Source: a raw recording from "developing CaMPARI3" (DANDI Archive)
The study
CaMPARI is a fluorescent calcium sensor that violet light converts permanently from green to red while calcium is high. It also dims reversibly on binding calcium, the opposite sign to GCaMP. The authors expressed CaMPARI1 and candidate variants in mice with viral vectors and compared them by two-photon imaging of the living visual cortex.

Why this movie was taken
It is one of many recordings for comparing variants. Mouse phpV16-1 (P60) received CaMPARI1 variant 16 by retro-orbital injection of a PHP.N-capsid virus. It was imaged at 950 nm, 130 µm deep by the recording's name, during visual stimulation whose type and timing are not stored. Left: fluorescence. Right: same area, fall below each pixel's 85th percentile in the clip, in estimated-noise units, from 1 (black) to 10 (white). The clip runs 0-59.6 s in 150 frames, 12 raw frames averaged in each, smoothed in time and space. It is a 172x172 px crop of a 512x512 field, enlarged 2-fold; scale not recorded. Crop and excerpt were chosen using the authors' traces, not at random. Contrast is fixed. Motion and bleaching are uncorrected; noise, movement, bleaching, stray light or vessel shadows can also show on the right.

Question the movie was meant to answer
Does the fluorescence of this variant change during visual stimulation, and if so where, when and for how long?

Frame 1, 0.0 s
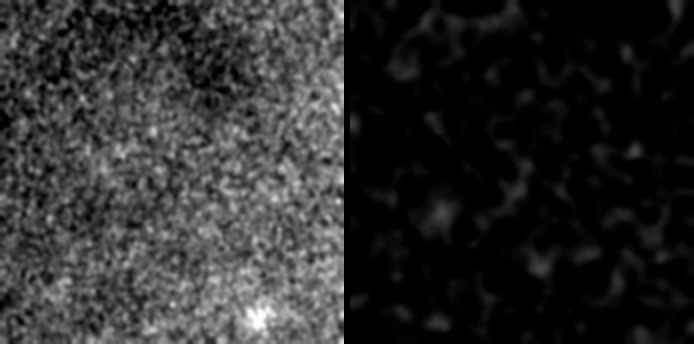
The tissue is upper visual cortex in a living mouse, probably near the layer 1/layer 2 border, where neuronal cell bodies sit in a dense neuropil of dendrites and axons. AAV-PHP.N crosses from blood into brain and in other work favours neurons, so the diffuse fluorescence is probably CaMPARI1 variant 16 in neuropil and somata together. When visual input makes a neuron fire, voltage-gated channels admit calcium, the sensor's calmodulin domain binds it and the green form dims; as pumps and buffers clear the calcium, brightness should return. Activity should therefore appear as a local fall in fluorescence and a rise in the map. The recording tests whether this variant dims enough, in single cells, to be seen during stimulation.

At this moment the tissue shows no strong response. Labelling is dim and grainy, with one compact bright spot, perhaps a strongly expressing soma, and a broad dark zone that probably lies under or contains a vessel. The map holds only weak, scattered patches. The most soma-like overlies slightly darker neuropil left of centre; it could be a neuron with modestly raised calcium, but a single frame cannot separate that from noise. Whether a stimulus is on is unknown.

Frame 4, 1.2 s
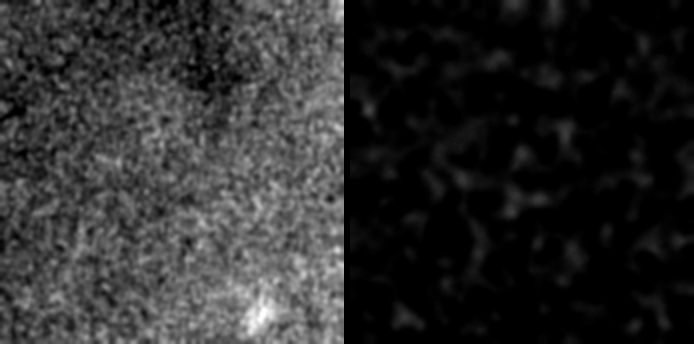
The cortex stays near its baseline over this 1.2 s: no neuron or patch of neuropil shows a sustained dimming that would mark a calcium rise. The soma-like patch left of centre weakens within about 0.4 s and is then lost among the scattered flicker. If it was a neuron, its calcium was falling and its sensor recovering brightness as the clip began. However, other weak patches come and go just as quickly at unrelated places, so chance variation in the few photons from this dim labelling explains it equally well, and the earlier hint of raised calcium is now weaker.

The bright, probably strongly expressing structure keeps its brightness, with only a small change in outline, so it gives no sign of calcium entry. Either no effective stimulus is driving these cells yet, or their calcium changes are too small or brief for this variant to report above noise.

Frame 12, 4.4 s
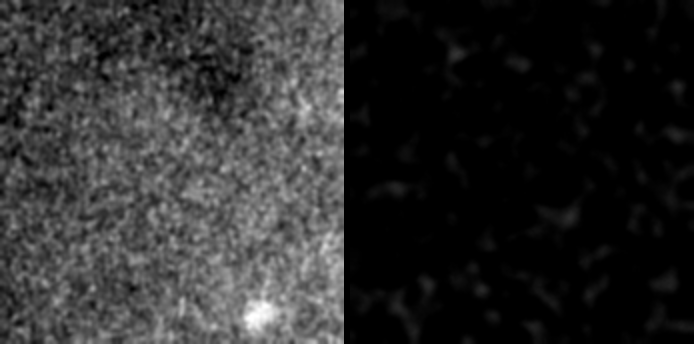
The cortex shows no local response, but the labelled tissue brightens as a whole from about 2.4 s, by about 0.8% of the recorded signal by 4.4 s. The map's weak patches shrink from about 13% to 4% of the area, and none holds its place long enough to be a responding neuron. This widespread recovery is the opposite of what bleaching would cause. It could mean that calcium in the neuropil is settling as background firing eases, leaving more sensor in its bright, unbound form, but a small change in focus, laser power or stray light would look the same.

The bright, probably strongly expressing soma changes from a ragged, elongated outline to a compact, rounder and perhaps brighter one. A calcium rise would dim it, so it shows no sign of firing. It does not shift its position, and photon noise around a still body can alter an outline this much, so the change of shape says little about calcium or movement. There is still no sign of a visual response.

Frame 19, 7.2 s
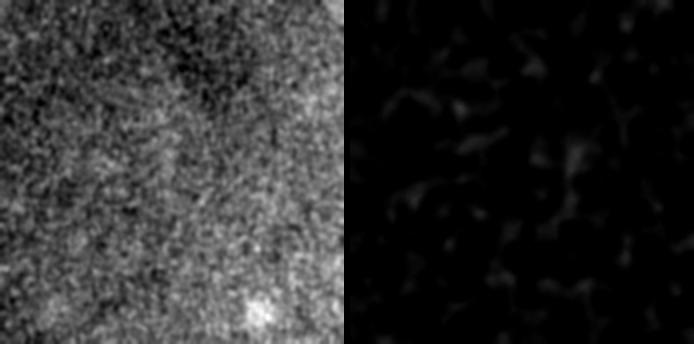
The cortex shows no clear local response between 4.4 and 7.2 s: no neuron dims and stays dim as it would if calcium entered during sustained firing. The tissue-wide brightening reached by 4.4 s holds through 7.2 s, so it was not a brief flicker. Neuropil calcium that has settled and stayed low could do this, but so could a lasting small change in light or focus. Weak map patches remain sparse and fade within a few frames.

The best candidate is a weak, elongated patch right of centre, hinted at by 6.8 s and stronger at 7.2 s. It could be neuropil or a process with slightly raised calcium, but it is no stronger than earlier flicker, and only persistence would support that reading.

Two faint, soma-sized areas, left of centre and near the lower left, look slightly brighter from about 5.2 s. Brightening argues against calcium entry there; they are probably weakly expressing cells that stand out or fade with photon noise. The bright, probable soma varies slightly without a matching rise in the map, so it probably remains quiet.

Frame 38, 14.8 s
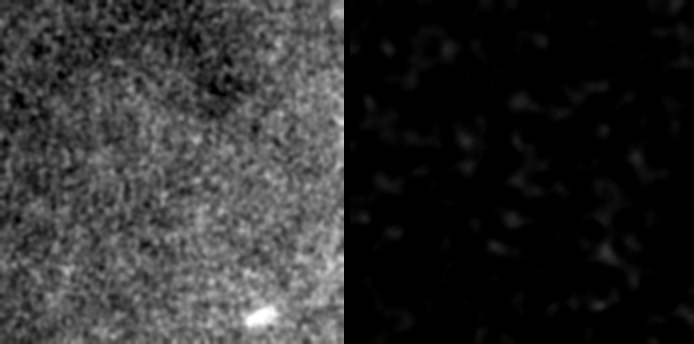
The cortex shows no local response from 7.2 to 14.8 s, with no neuron or neuropil patch showing the lasting dimming that repeated calcium entry would cause. The tissue as a whole stays at its brighter level apart from a slight, brief dip near 9 s, so the neuropil gives no sign of a sustained calcium rise. The elongated patch right of centre, the best candidate at 7.2 s, is gone by 8.4 s, so it was probably noise rather than a responding process. Later patches appear at new places and do not last.

The faint, soma-sized area left of centre keeps nearly the same contrast with its surroundings from 13.6 to 14.8 s, although its outline blurs and weak map patches lie near it. It therefore gives no sign of a calcium rise.

The bright structure is rounded at 13.6 s but a narrow, intense streak at 14.8 s. Calcium would dim it without reshaping it, and it does not change position. Photon noise can redraw a small body this much, so the streak neither weakens nor supports calling it a soma.

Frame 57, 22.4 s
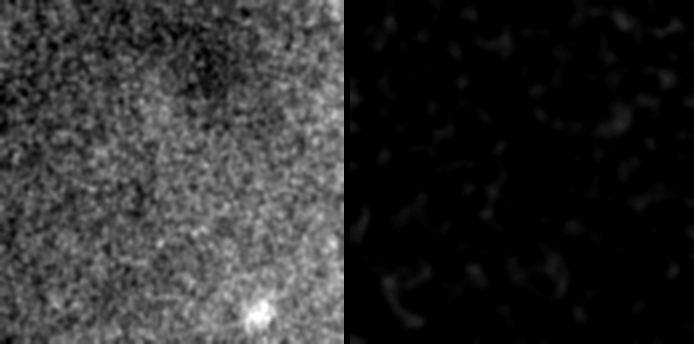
The cortex dims broadly twice between 14.8 and 22.4 s, but no single neuron responds. The labelled tissue is slightly darker near 16.8 s, then falls by about 0.8% of the recorded signal from 17.6 s to a low at 19.2-19.6 s and recovers by 20.8 s. Calcium rising together in many axons and dendrites could do this, but so could a brief change in focus, laser power or stray light. The map patches that multiply during the second dip do not hold their places as cells driven by a stimulus should.

At 22.4 s two curved patches appear, one near the lower left and one right of centre above the bright structure. A soma with its sensor outside the nucleus could dim as a ring, but these are no stronger than earlier flicker and need to persist.

The bright structure returns from a streak to a rounded spot by 16.0 s and then stays bright, giving no sign of calcium entry. The faint, soma-sized area left of centre stands out at 20.0 s, as the rest of the tissue is darker, and is weaker at 22.4 s. The presumed vessel shadow changes outline no more than photon noise would allow, so it gives no evidence of dilation or movement.

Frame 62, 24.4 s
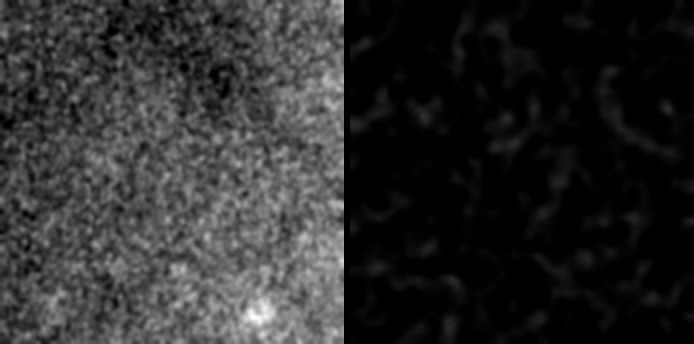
The cortex dims broadly from 23.2 s, by about 0.8% of the recorded signal by 24.4 s, but no single neuron responds convincingly. Weak map patches become more numerous over most of the area, where a driven cell would give one compact, lasting patch. A small calcium rise spread through the neuropil, as many axons and dendrites become active together, could produce this. So could a slight focus shift, stray light or a drop in laser power. The similar dip at 19.2-19.6 s had recovered by 20.8 s.

The two curved patches of 22.4 s do not hold: the one right of centre is gone by 22.8 s and the lower-left one breaks up by 23.2 s, so neither was probably a responding soma. An oblique streak right of centre spans 24.0 and 24.4 s, still too briefly to call a process.

The bright structure becomes smaller and somewhat dimmer from 23.2 s. Calcium could dim it, but the fall is within the scatter expected from photon noise and the map gives no strong signal there, so it is not evidence of firing.

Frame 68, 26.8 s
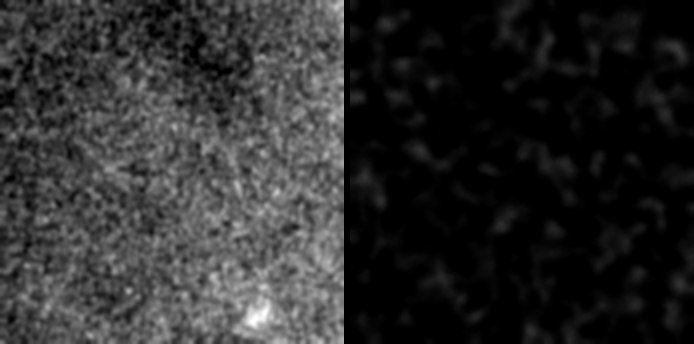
The faint, soma-sized body left of centre dims at 24.8-26.0 s, the best candidate so far for a calcium rise in a labelled cell. It loses most of its contrast with the surrounding neuropil by 25.2 s, when a compact map patch lies over it, and has largely recovered by 26.4 s. A short burst of firing could do this as calcium bound the sensor and was then cleared. The bright structure stays bright meanwhile, so a shared loss of focus is a less natural explanation. However, the cell is dim, and unlabelled places occasionally fall as far through photon noise, so one brief event is not secure.

The tissue as a whole does not return to its level before 23 s: it rises slightly at 25.6-26.0 s and dims again by 26.8 s. Shared neuropil calcium, focus or light could each cause this, and it has not settled into particular cells. A weak patch in neuropil near the upper right changes form from 25.2 to 26.8 s, and a small dark spot right of centre lasts only from 24.8 to 25.6 s; both could be noise.

The bright structure briefly looks ring-like at 25.2-25.6 s, as a soma with sensor excluded from its nucleus might, but noise can produce such a gap in a filled body.

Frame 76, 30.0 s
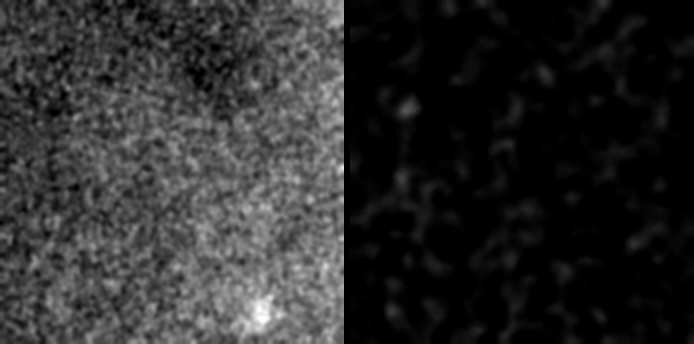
The cortex stays slightly dim as a whole, lowest near 27.6 s and partly recovered by 29.2 s, while a small site left of centre, level with the lower edge of the vessel shadow, gives the most lasting local hint of a calcium rise so far. A compact patch of dimming appears there by 28.4 s, holds its place and is clearest at 30.0 s. A neuron or cluster of processes with calcium raised for about two seconds could produce this. It is still weak, though, and no soma outline is visible in that dim neuropil, which lies well away from the faint soma that dimmed at 25.2 s. Temporal smoothing can also prolong noise.

The faint soma itself has regained its usual contrast by 28.4-28.8 s, so its dimming did not continue. A fainter site near the lower left recurs from 28.0 to 30.0 s, beside a process-like streak that lasts until 28.8 s, but neither exceeds flicker elsewhere. The upper-right neuropil patch of 26.8 s does not persist, and a new one beside the vessel shadow is gone by 29.6 s. The bright, possible soma changes outline but stays bright, so it shows no calcium entry.

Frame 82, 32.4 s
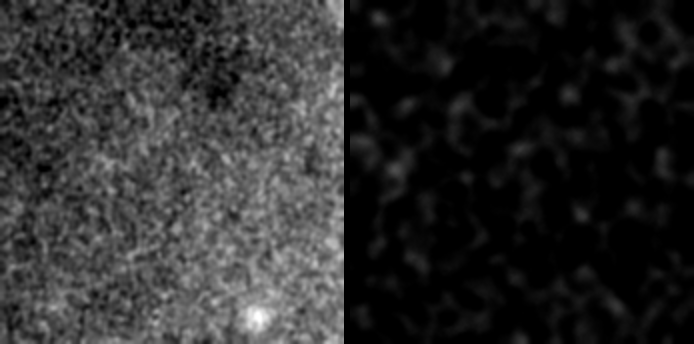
The cortex shows no lasting local response, and the small site left of centre loses its dimming after 30.4 s. If its calcium had risen, it had recovered by 30.8 s. With no soma visible there, a brief event in neuropil and noise remain equally possible. From 31.6 s the labelled tissue begins to dim broadly again, by about 0.4% of the recorded signal by 32.4 s, which shared neuropil activity, focus or a change in light could each cause.

A second patch lies within the presumed vessel shadow at 30.4-30.8 s, becomes a faint streak at 31.2 s, and is replaced by a spot at the shadow's lower tip from 31.6 to 32.4 s. There is little labelled tissue in the shadow to respond, and so few photons come from it that noise probably explains these spots better than successive neurons firing.

The faint, soma-sized area left of centre shows a clearer oval outline at 31.2-31.6 s, then blurs without losing much contrast, which argues against calcium entry. Neuropil farther left darkens slightly from 32.0 s with weak map patches, as part of the broader dimming. The bright, possible soma becomes rounder but stays bright.

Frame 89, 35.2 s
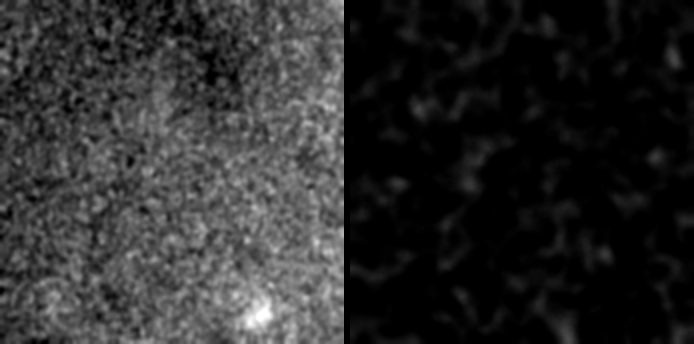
The cortex dims broadly to a low at 34.0-34.4 s and starts to recover by 35.2 s, with only brief local hints within it. Weak map patches cover about 19% of the area at 34.4 s and 13% at 35.2 s, without settling into cells. Many processes becoming active together could do this, but a focus shift or a change in light fits as well, and the recovery shows that bleaching alone did not cause it.

The neuropil dimming at far left noted at 32.4 s fades through 33.2 s and is gone by 34.4 s, so it did not grow into a response. A central patch holds its place from 32.8 to 33.6 s, then disappears.

Dim neuropil left of centre, near the lower level of the vessel shadow, dims from 34.0-34.4 s, most compactly at 34.8 s, and weakens by 35.2 s. Its centre lies most of a cell's width from the candidate of 30.0 s. Recurrence would favour an active cell or cluster of processes, but the match is partial and this patch coincides with the broad dimming.

A patch beside the bright, possible soma also lasts from 34.4 to 35.2 s. That structure keeps its brightness, so the patch gives no evidence of calcium entry into it.

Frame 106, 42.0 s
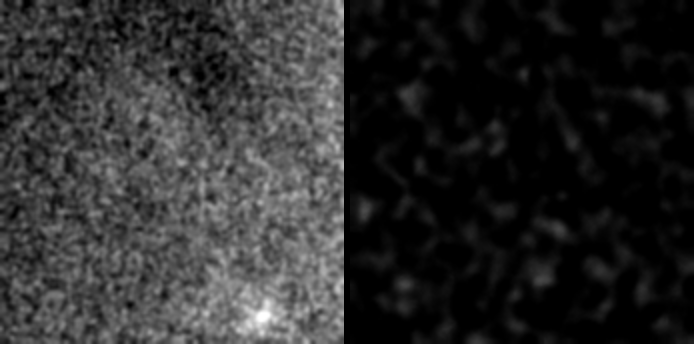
The cortex first brightens, by about 0.7% of the recorded signal to a high at 36.4-36.8 s, then dims again from 40.0 s by a similar amount. No neuron responds alone. Calcium falling and then rising across many processes could produce such a swing, as could focus or a change in light; the rise shows that bleaching is not the only influence. Neuropil left of centre, the possible recurrence of the 30.0 s candidate, has lost its dimming by 36.4 s, as has the site beside the bright structure, so an active cell there would have had only a brief calcium rise.

Patches at the lower end of the vessel shadow at 40.8 s, and an oblique streak there at 42.0 s, appear as the whole tissue dims and are no stronger than flicker elsewhere.

The bright structure seems dark-centred at 37.6-38.4 s, but noise in a filled body can do this, so it adds little to the case for a soma with sensor excluded from its nucleus. It becomes a compact, slightly dimmer spot by 41.6-42.0 s without a matching map signal, within its usual scatter and therefore no evidence of firing.

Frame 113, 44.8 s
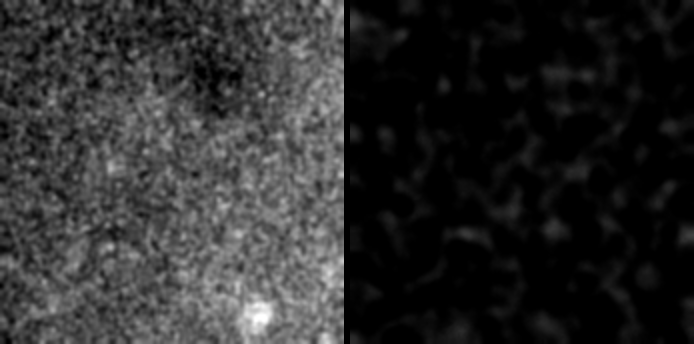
The cortex reaches its deepest broad dimming of the clip so far at 42.8-43.2 s, about 1.2% of the recorded signal below its 36.4 s high, and recovers most of the way by 44.4 s. Weak patches then cover about a fifth of the map, but none stays as a responding cell. A calcium rise shared by many processes could cause this, and so could focus or a change in light; the quick recovery argues against bleaching.

The faint, soma-sized area left of centre does not join in: it brightens from 43.2 s, is clearest at 44.0 s and shrinks to a small spot by 44.8 s. Falling calcium would release sensor into its bright form, but there is no lasting dimming there beforehand, so photon noise is as likely. The bright, possible soma dims slightly at 43.2-43.6 s and rebounds as a rounded body by 44.4 s, while faint rounded structures emerge near the lower left. A shared focus shift is possible, but these bodies do not move sideways or dim together, so it is not shown.

A thin curved patch of dimming above one lower-left structure holds from 44.4 to 44.8 s. It could be calcium in a cell's rim, but it is too brief to separate from noise.

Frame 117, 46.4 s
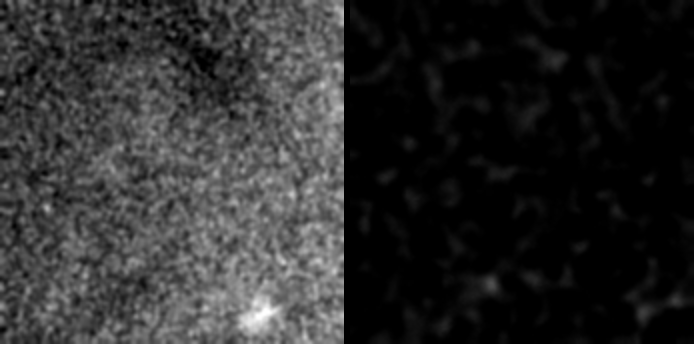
The cortex dims slightly again near 45.2 s and recovers by 46.4 s, and the local hints of raised calcium from the previous interval do not last. The thin curved patch above a lower-left structure holds to 45.2 s but is gone by 45.6 s, so calcium in a cell's rim is no better supported. Neuropil right of centre contains a small dark spot with a matching map patch from 44.8 to 45.6 s, lost by 46.0 s. A brief calcium rise in a process could do this, but so could noise prolonged by temporal smoothing.

The faint, soma-sized area left of centre looks blurred by 46.4 s but keeps its usual contrast with the neuropil, so it shows no calcium entry. The bright, possible soma narrows to an oblique streak and the vessel shadow seems longer; noise on a still image can do both, so neither shows that the tissue is moving. Weak patches near the lower right at 46.4 s are too recent to call a response.

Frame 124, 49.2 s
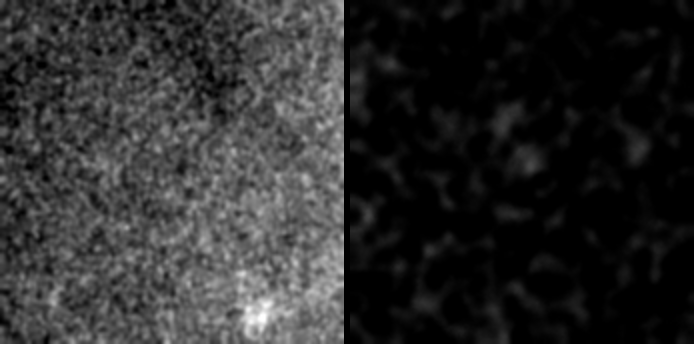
The cortex dims slightly and broadly from 47.6 s, by about 0.4% of the recorded signal by 48.4 s, but no neuron shows a secure calcium response. Map patches rise from about 9% of the area at 47.2 s to 15% at 48.4 s. Calcium rising in many processes together could do this, but so could a focus shift or a change in light.

Within it, a small site left of centre, beside the faint soma, stays dim from 48.0 to 48.8 s, then is lost; the soma itself keeps its contrast. If calcium rose at that site, it recovered within about a second. A larger, roughly soma-sized patch near the centre appears at 48.8 s and holds at 49.2 s, with a weaker one just above. It is the best current candidate, but smoothing links neighbouring frames and no cell outline is visible there.

The bright, possible soma goes from compact to streaked and then ragged, while a thin, process-like streak emerges near the lower left from 48.4 s. The bright body stays in place, and noise can account for its outline, so neither change explains the dimming. The lower-right patches of 46.4 s have largely gone by 47.2 s.

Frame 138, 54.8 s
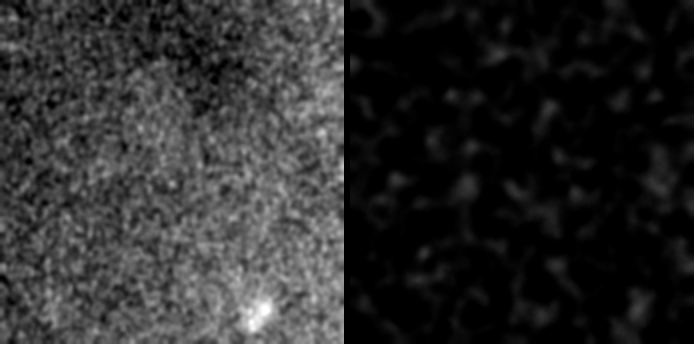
The cortex shows no sustained local calcium response, but the slight broad dimming that began near 48 s does not ease: the labelled tissue stays close to its 49.2 s level through 54.8 s. A lasting small rise in neuropil calcium could do this, but slow bleaching, focus or a change in light could equally hold it there. The roughly soma-sized patch near the centre, the best candidate at 49.2 s, is lost by 50.0 s. If a neuron there had fired, its calcium fell within about a second; with no cell outline visible, noise explains the patch as well.

Neuropil at the lower right edge of the vessel shadow dims at 51.2 s and recovers by 52.0 s, too briefly to separate calcium entry from noise. Patches right of centre at 54.0 s, and at the right and lower right at 54.8 s, are each too recent to call responses.

The bright, possible soma goes from ragged to compact and oblique but stays bright, so it shows no calcium entry, and the faint soma left of centre keeps its contrast. Any activity here remains below what this dim labelling reveals above noise.

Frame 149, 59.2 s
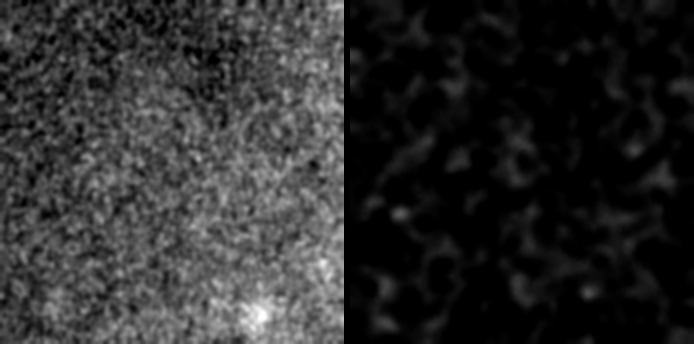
The faint, soma-sized body left of centre dims toward the end of the clip, the second such event in this probable cell. It is clearest at 55.6-56.8 s, then loses contrast steadily and is down to about a quarter of that by 59.2 s, with a weak map patch over it from about 58.0 s. Calcium entry during firing could do this, and recurrence in the labelled body that dimmed at 25.2 s makes an active cell somewhat more plausible. The fall is shallow against photon noise, however, and the tissue elsewhere also stays slightly dim, so it is not secure.

Neither patch at the right and lower right at 54.8 s holds its form to 55.6 s. Neuropil left of centre contains a small dark spot with a matching map patch at 56.8 s, lost by 57.6 s; a brief calcium rise in a process or noise would look alike. A patch near the centre roughly recurs from 58.4 to 59.2 s and is then partly ring-like. A soma with its sensor outside the nucleus could dim this way, but no cell outline is visible.

The bright, possible soma becomes more diffuse and slightly dimmer by 59.2 s, within its usual scatter and with a map spot only beside it. This clip gives no convincing evidence that the variant reported visual activity here, though the neurons may still have fired.

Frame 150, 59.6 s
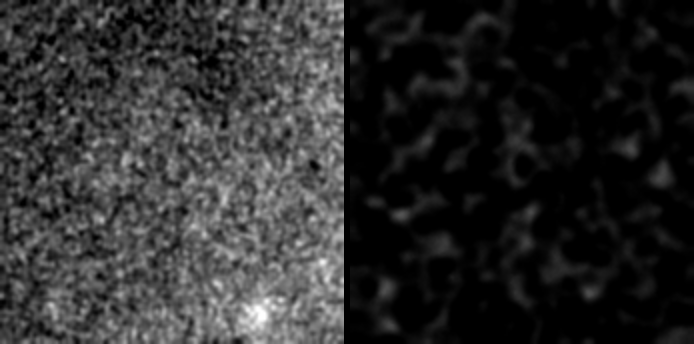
The cortex ends the clip with no neuron showing a secure calcium response. The faint, soma-sized body left of centre is still dim at 59.6 s although the map patch over it is weakening, so whether its sensor regains brightness, as clearing calcium would allow, cannot be seen. The partly ring-like central patch keeps its place but is slightly weaker. A soma with sensor excluded from its nucleus could still explain the ring, but smoothing links these two frames and no matching cell outline is visible. A similar faint ring also appears near the vessel shadow, where none was seen at 59.2 s, so such shapes can probably arise from noise, which weakens the soma reading. A small patch near the right edge strengthens slightly, too late to test.

The bright, possible soma stays bright and looks slightly more compact, so it shows no calcium entry. Over the whole minute, candidate local dimmings lasted only a second or two. Either these neurons responded little, or this dim labelling hid their responses in photon noise; without stimulus times the clip cannot separate these.

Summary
In this visual cortex, a neuron that fires should admit calcium, which binds CaMPARI1 variant 16 and dims it; brightness should return as pumps and buffers clear the calcium. Over 59.6 s no labelled cell gave a secure response. What changed most reliably was the tissue as a whole: all parts of the area brightened together from 2.4 to 4.8 s, dimmed around 19.2-19.6, 24.8, 34.0-34.4 and 42.8-43.2 s, and recovered fully after the first dip but only partly after the later ones. Each swing was about 0.4-1.2% of the recorded signal, and the average level was about 1% lower by the end, which may include bleaching. A faint probable soma left of centre lost most of its contrast at 24.8-26.0 s and again from about 58 s. Weak dimmings without a cell outline came and went, including left of centre (28.4-30.4 s, perhaps again nearby at 34.0-35.2 s) and near the centre (48.8-49.2 s). The stronger map patches at 0.0 and 59.6 s coincide with grainier images, probably because smoothing has fewer neighbouring frames at the clip's ends. The bright, possible soma stayed bright and in place; its changes between spot and streak are no larger than photon noise would give, so the movie shows no clear tissue movement.

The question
The movie answers only partly. It shows no secure fluorescence change attributable to visual stimulation, so no response site, onset or duration can be given. The best candidate in a labelled body is the faint soma, dim for about 1.5 s around 25.2 s and dimming again at 58.0-59.6 s; about one place in forty of the same size dips as far at some time by chance. The neuropil site clearest at 30.0 s is gone by 30.8 s, and the central patch is lost by 50.0 s. This does not show that the variant fails. In another recording of the same mouse, a much brighter soma stayed dim for about 14 s and then brightened by nearly a tenth without moving, and in a variant 17 clip a soma fell by about 30% within seconds. No labelled body here did anything comparable. In other work about one in eight V1 neurons expressing CaMPARI1 responded to gratings shown for 4 s each (PMC9871923), so a small crop with few labelled cells may hold no responder. Missing stimulus times and dim labelling leave silent neurons, small calcium rises and poor sensor dimming all possible.

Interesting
1. The faint soma left of centre dims at 24.8-26.0 s and again from 58 s, while the bright structure stays bright. It could be a weakly expressing neuron firing briefly. Confidence is low, because the cell is barely brighter than the neuropil. Stimulus-aligned repeats, or a second calcium sensor, would test it. The neuropil sites at 30.0 and 34.8 s lie most of a cell's width apart and have no visible cell, so they are weaker candidates.

2. The whole labelled area brightens and dims together over several seconds. Shared neuropil calcium is possible, but focus, laser power, blood-volume changes or stray light from the stimulus would also act broadly. Confidence that the swings are real is high; confidence in a calcium cause is low. Stimulus times, a calcium-insensitive reference fluorophore and a recording of laser power would separate these.

3. The bright structure seems dark-centred at 25.2-25.6 and 37.6-38.4 s, but averaged over the clip it is a filled oval, brightest in the middle. It is probably a soma, though a process or autofluorescent material is possible. Confidence in its identity is moderate to low. A z-stack, an unlabelled control and violet photoconversion would test it.

